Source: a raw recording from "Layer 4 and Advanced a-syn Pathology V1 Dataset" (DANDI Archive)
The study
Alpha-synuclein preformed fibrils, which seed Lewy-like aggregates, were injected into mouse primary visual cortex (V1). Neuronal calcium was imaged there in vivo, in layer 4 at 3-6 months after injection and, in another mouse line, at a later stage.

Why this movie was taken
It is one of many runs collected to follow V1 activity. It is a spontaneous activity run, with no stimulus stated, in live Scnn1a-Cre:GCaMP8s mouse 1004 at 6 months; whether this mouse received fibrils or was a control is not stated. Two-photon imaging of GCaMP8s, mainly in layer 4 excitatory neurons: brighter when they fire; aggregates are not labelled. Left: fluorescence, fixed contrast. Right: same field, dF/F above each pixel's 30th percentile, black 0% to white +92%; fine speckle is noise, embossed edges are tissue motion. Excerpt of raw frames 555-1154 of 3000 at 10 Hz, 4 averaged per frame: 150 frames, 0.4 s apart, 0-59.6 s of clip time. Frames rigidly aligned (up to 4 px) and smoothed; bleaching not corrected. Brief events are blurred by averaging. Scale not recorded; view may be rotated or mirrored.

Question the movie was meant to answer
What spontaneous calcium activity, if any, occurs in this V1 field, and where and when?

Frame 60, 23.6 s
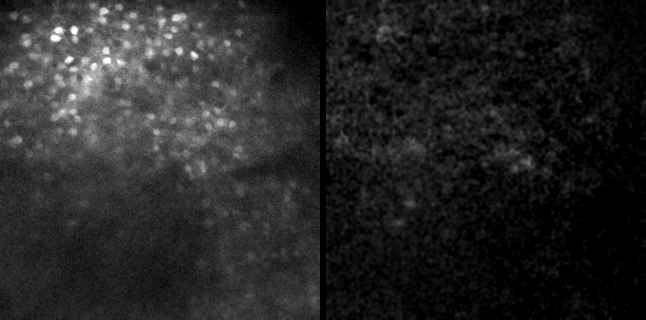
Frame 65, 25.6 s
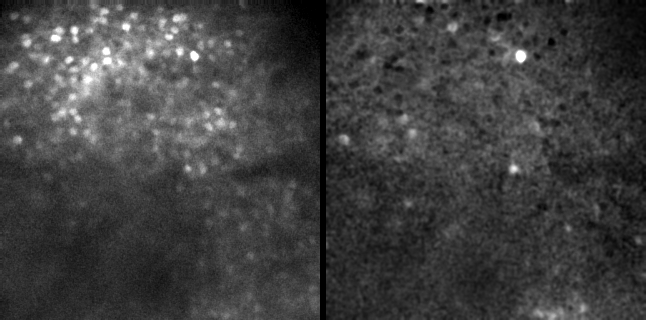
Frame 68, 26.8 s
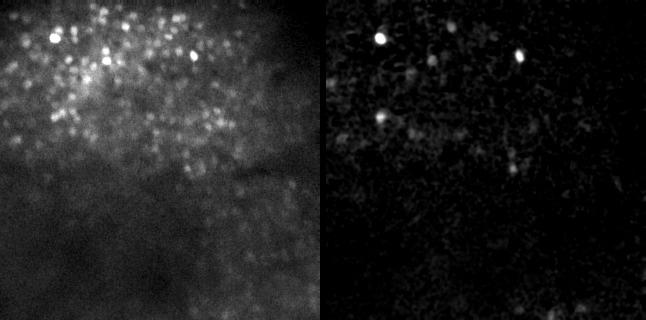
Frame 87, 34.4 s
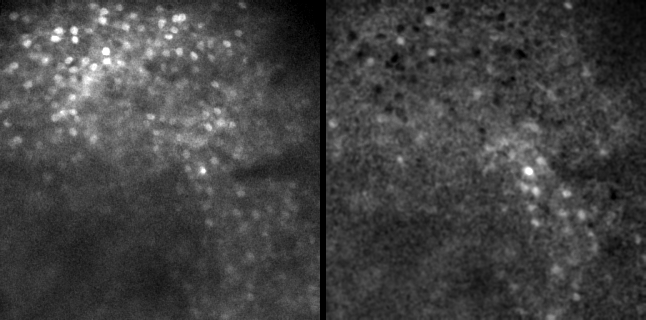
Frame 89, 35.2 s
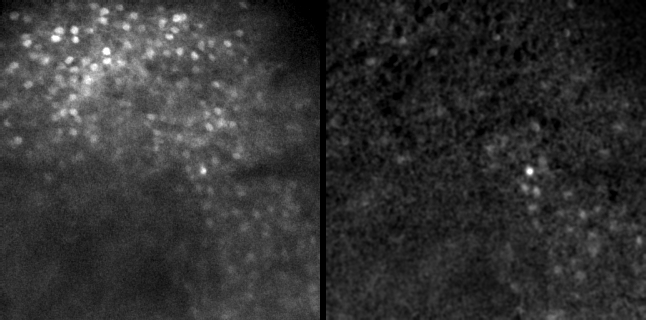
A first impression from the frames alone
A whole local pattern of somata plus a diffuse patch recurs about 22 s apart. Seen: at 34.4 s and 56.0 s the same bright neuron, its close companions, a neuron farther along and a patch wider than a soma on the same side are all raised together. A weaker diffuse patch is already in about that place at 23.6 s. The balance differs: the neuron farther along is stronger at 56.0 s, and one companion weaker. Inference: the patch could be local axons and dendrites of a recurring assembly, or its out-of-focus members. The recurrence of the diffuse part adds to the soma recurrence already reported, but shared haze could inflate it.

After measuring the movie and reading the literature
A scattered group of neurons fires twice together
In resting mouse visual cortex, largely the same neurons, some clustered and more scattered across the view, were active in two episodes within one minute, with a faint glow beside the cluster, and comparable repeats occurred in all four other recordings checked, so this looks ordinary.

First, what could not be tested. The decisive checks, match counts over 3000 frames and which rises first at 10 Hz, need data not supplied. Only two events exist in this excerpt, and the second runs past its end.

The somata recur. Five of six named cells are clearly up in both events; the sixth, the neuron farther along, is weak in the first (z 2.5). A template from 34.4 s matches 56.0 s at r=0.80 after haze regression, above all shifted positions (at most 0.44). With independent baselines it is 0.74, against 0.23 for other times and 0.15 for other places.

But the pattern is not confined to this spot. Of 152 cells, 17 are up in both events and 10 of these are far from the cluster, where independence predicts 2.7. Near the cluster it is 7 against 4.7. A scattered group or shared brain state fits better than a purely local assembly; the cause is untested.

The diffuse patch is the weak part. Its raw signal is nearly all field-wide glow (r=0.94). Soma-sized spots carry most of its excess. Between spots it rises 0.066 and 0.098 with own baselines; the first value lies inside the range of other times (max 0.073). Jointly 1.4% of 483 boxes do as well, and the best are around the somata. Dim or defocused cells on top of haze may explain it; local axons and dendrites remain possible.

Three further claims fail. The 23.6 s brightening is centred elsewhere and does not match the patch. The parts do not all rise together: in the second event the anchor is up for about 3 s before the patch and farther cell, and at about 44 s it fires without the other five. And 22 s is a single interval.

Alignment, smoothing and averaging could not make the same cells appear twice, though they can blur onsets and spread bright cells. A focus shift is the main artefact left. It is unlikely because neighbours change by different ratios and at different times, residual motion is at most 0.5 px, and visible cells elsewhere change by a median of -0.001; without depth data it stays open.

The kind of event is common: repeats above a shift null occur in 26 of 42 windows here and in 30-40 of 42 in all four other movies, one of them a grating run. The nearest known result is recurring spontaneous ensembles in layer 2/3 (PMC8376248); coherent V1 neuropil is also established (PMC5519560). The record reports neither, and fibril status is unknown. What is left is a layer 4 example seen twice.

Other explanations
1. Patch is haze plus dim or out-of-focus cells (about 0.5 for the patch). For: r 0.94 with haze; spots carry most of the excess; event 1 inside the temporal null; similar or larger residuals elsewhere, including the cell-poor lower left (z 4.4 and 5.2). Against: haze peaks of like size at 25.6, 45.2, 50.8 s leave small residuals (0.032, 0.022, 0.020 versus 0.119, 0.141); but 46.0 s gives 0.074 with the anchor only slightly up.
2. Focus shift bringing the same cells into plane twice (about 0.1). For: step and plateau of the anchor from 52.4 s at a haze peak; recurrence is field-wide. Against: neighbours change by different ratios and at different times, the anchor alone at 44 s; residual shifts at most 0.5 px; visible cells elsewhere change by median -0.001 (IQR ±0.021) though 7% exceed 0.1; local r 0.78 after gradient and blur terms. No z-stack exists to settle it.
3. Global state drives many cells including these (about 0.4 as the cause; compatible with the best explanation). No behaviour is stored.
4. Chance overlap of independent cells (about 0.1): only two events, chosen because they looked alike.
5. Optical spread from the anchor (under 0.05 as full account): anchor half-bright for about 3 s without a clear patch.

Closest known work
Nearest: PMC8376248 (opened, passages): spontaneous and evoked ensembles of mouse visual cortex recurring within sessions and over weeks. Same: same neurons co-active again without a stimulus. Differs: layer 2/3, GCaMP6, many repeats with shuffled tests; no diffuse patch in the passages read. Left as new here: only the layer 4 setting and a possible local glow, each in two events of one mouse.
PMC5519560 (opened, passages): V1 neuropil is coherent over 200 µm, falls gently with distance and follows mean cell activity. Differs: layer 2/3, gratings, no identified recurring group.
PMC8643497 (opened, passages): fibril-seeded mice show more spontaneous activity, and higher pairwise correlation during whisking but not stationary epochs. Differs: somatosensory layer 2/3; injection status unknown here.
PMC4338011 (abstract only): spontaneous and evoked ensemble patterns in V1, awake versus anaesthetised.

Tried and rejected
Not possible: the requested match count over 3000 frames and the 10 Hz order of patch and somata (150 averaged frames supplied); z-position; behaviour.
Came out against the finding: distant cells repeat too; the patch's event 1 excess is within its temporal null (0.066 against max 0.073); box residuals correlate across the whole field between events (0.92; 0.74 with own baselines), a shared field-wide gradient; the 30.0-33.6 s run-up belongs to event 1 and is not a further repeat.
Discounted: crowd recurrence 0.59-0.63 shared one haze fit. With own baselines: crowd 0.34 (null max 0.28), right side 0.58 (0.35), lower left 0.21 (0.08), but upper right 0.45 is under its null max of 0.60. The circular-shift test of the patch is weak with two epochs.
Processing: rigid alignment, smoothing, 4-frame averaging and the 30th-percentile baseline cannot create the same cells twice; the recurrence was recomputed from the left panel (about 0.1% of its pixels saturated). Averaging can blur onsets into apparent synchrony; smoothing can spread bright cells into their surroundings; uncorrected bleaching can tilt box comparisons. The excerpt decides that there are two events and cuts the second. A uniform light leak was rejected: the haze slope rises with baseline, 103 to 327 units.

